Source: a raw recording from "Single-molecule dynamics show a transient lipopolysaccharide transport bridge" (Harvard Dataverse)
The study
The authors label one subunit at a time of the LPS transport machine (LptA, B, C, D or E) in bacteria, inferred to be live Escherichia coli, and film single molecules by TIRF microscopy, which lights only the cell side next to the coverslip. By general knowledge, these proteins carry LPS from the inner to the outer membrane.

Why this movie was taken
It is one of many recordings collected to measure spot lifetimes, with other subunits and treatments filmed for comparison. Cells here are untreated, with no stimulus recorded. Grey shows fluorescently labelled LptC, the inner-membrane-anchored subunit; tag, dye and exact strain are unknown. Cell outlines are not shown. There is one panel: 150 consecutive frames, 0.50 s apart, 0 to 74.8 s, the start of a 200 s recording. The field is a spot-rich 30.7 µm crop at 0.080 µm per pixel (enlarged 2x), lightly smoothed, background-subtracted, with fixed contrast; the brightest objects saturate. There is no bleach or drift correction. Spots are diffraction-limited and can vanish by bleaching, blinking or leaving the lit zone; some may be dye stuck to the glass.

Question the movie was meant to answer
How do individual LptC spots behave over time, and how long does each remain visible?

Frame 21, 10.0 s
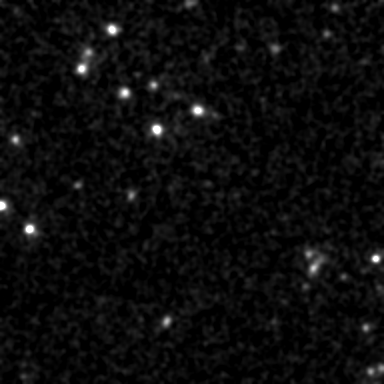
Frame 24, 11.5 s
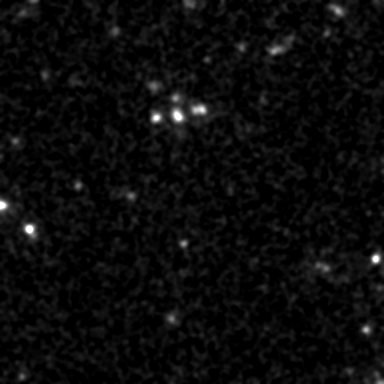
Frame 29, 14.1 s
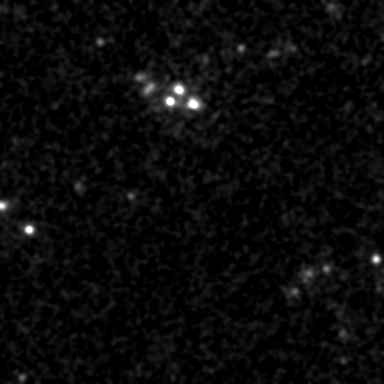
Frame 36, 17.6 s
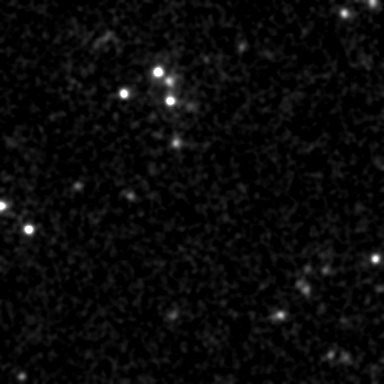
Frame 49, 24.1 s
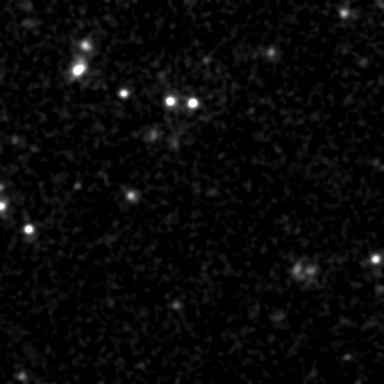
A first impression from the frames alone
The same LptC site is held twice, with a gap of several seconds between. The frames show a compact bright LptC spot here at 10.0-10.5 s. The site is empty at 12.6, 14.1 and 14.6 s. A spot reappears at 17.1 s and holds to 24.1 s. By eye the two periods agree to about 0.1 µm, far tighter than the 1-2 µm over which LptC usually wanders on these cells. The notes treated them as unrelated holds, and the summary found no general excess of site reuse. Inference: a stable outer-membrane partner such as LptD/E could have recaptured an LptC, so the anchor outlives the bridge. Alternatives are one bound label in a long dark state, repeated sticking of label to the glass, or chance.

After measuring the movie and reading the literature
LptC site held once; earlier visit wandered
A labelled LptC molecule sat still at one spot for about seven seconds, but the earlier "visit" there was a moving spot that was near the place for only two frames, so the movie does not show one site being held twice.

The tests that would show a waiting partner, two colours and a cell outline, cannot be run here, and the test that can be run, sub-pixel position, went against two holds.

LptC, the inner-membrane end of the lipopolysaccharide bridge, sometimes stops moving, presumably when joined to a partner. The first reader proposed that one place held LptC twice, so that an outer-membrane anchor might outlive the bridge.

The bright-dark-bright sequence is real: a spot in frames 20-23, eleven dark frames (5.5 s), and a spot again in frames 35-49. Only one of the two periods is a hold. The second scatters by 20 nm, like a spot stuck to the glass. The four positions of the first lie 275, 22, 74 and 385 nm away, with steps of 261, 69 and 415 nm. A planted static spot scatters by only 8-14 nm, and a planted four-frame first hold is recovered in 50 of 50 trials, whereas the real data give one hold. The stills contained frames 21-22 and left out 20 and 23, so excerpting made a passing spot look still.

Frames 21-22 remain. Their mean is 43 nm from the later hold, so a one-second stop at the same place is not excluded. Other spots pass at 0.1-0.45 µm often enough to predict 0.57 detections within 100 nm; this visit gave two.

Do such stops recur more than chance? Double static holds with a truly dark gap are rare: one pair among 210 LptC holds in four movies, none among 80 LptB, two among 58 LptA. Two-frame stops near a hold are somewhat commoner than at nearby occupied places: before LptC holds 11 of 195 against 7.0 expected (P 0.10), after them 13 of 187 against 6.3 (P 0.013). LptB shows no excess; LptA does before holds (6 of 50 against 2.3, P 0.027). In the main movie alone it is 4 of 34 against 1.7. A survey including faint holds shows more repeats still, largely open to threshold fragmentation. These counts go against pure chance but are modest, untested for blinking, and not particular to LptC. Other labels blink for seconds (PMC7536177).

The best reading is a wandering LptC crossing a busy stretch of cell where an LptC later stopped. The mobility is seen; the cell, the identity of the molecules and any waiting anchor are untested. The image is a projection, so overlap is not proof of one molecular site. The claim covers this one event. The dataset record does not discuss site reuse, and the paper could not be opened.

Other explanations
1. Same label, mobile then dark or out of the lit zone, later bound: compatible with the pixels and not reuse of a held site. About 7%.
2. One immobile label blinking throughout: contradicted by frames 20 and 23 at 275 and 385 nm unless those two are other molecules. About 3%.
3. A lasting partner that paused LptC in frames 21-22 and caught one later: not excluded; needs two colours. About 6%. The modest excess of short stops fits it, but fits blinking, dim fragments of one label, or uneven accessible surface equally, and LptA shows it too.
4. Repeated sticking to glass: the first visit moves and moving spots surround the site, but no cell outline exists. About 2%.
5. Drift, saturation or excerpting creating the mobility: drift of about 0.5 px was removed with glass spot A, saturated pixels were fitted with a clipped model, and no frame repeats. About 2%. TIRF is a two-dimensional projection, so overlap in the image does not prove the same molecular site.

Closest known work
Nearest opened: PMC7536177 (passages). Same: single labels vanish and reappear over seconds, with long-tailed dark times. Differs: other fluorophores in localisation microscopy, no Lpt protein; here the first visit is mobile. Nothing is left as new: one hold plus one mobile pass.
PMC10842706 (source paper): not openable; only its title and record are known.
PMC13742822: opened, abstract-length text only, no match for transient or single-molecule; structures of bridge docking.
PMC8727689: not opened (listing); by abstract, Lpt complex stability after degradation of components, no single-molecule site reuse.
PMC7060040: not opened (listing); by abstract, KRas immobilised in small membrane domains of mammalian cells.

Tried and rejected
Tests that cannot be run: two-colour LptC and LptD, randomisation inside a cell outline (none shown; occupied positions 250-800 nm away were used instead), and the last 125 s of the recording (not supplied).
Right-edge spot B was noisy, so only glass spot A was used.
A reuse survey including faint holds gave non-permanent pairs <100 nm: 2, 7, 6, 2 in the four LptC movies, 14 in LptB, 25 in LptA, well above surrounding densities. This goes against pure chance, but threshold dropouts split one dim spot into several holds. With bright holds and longer allowed dropouts, 10 pairs remained in six movies, 7 with signal in the gap.
Earlier detections <100 nm: 13 against 4.9 expected over the main movie's holds after removing two long runs; runs are correlated, so a stop-based test replaced it.
The target centre in checks lacked the drift offset; the target count and planted control were redone in a check.
Literature searches found no matching report.

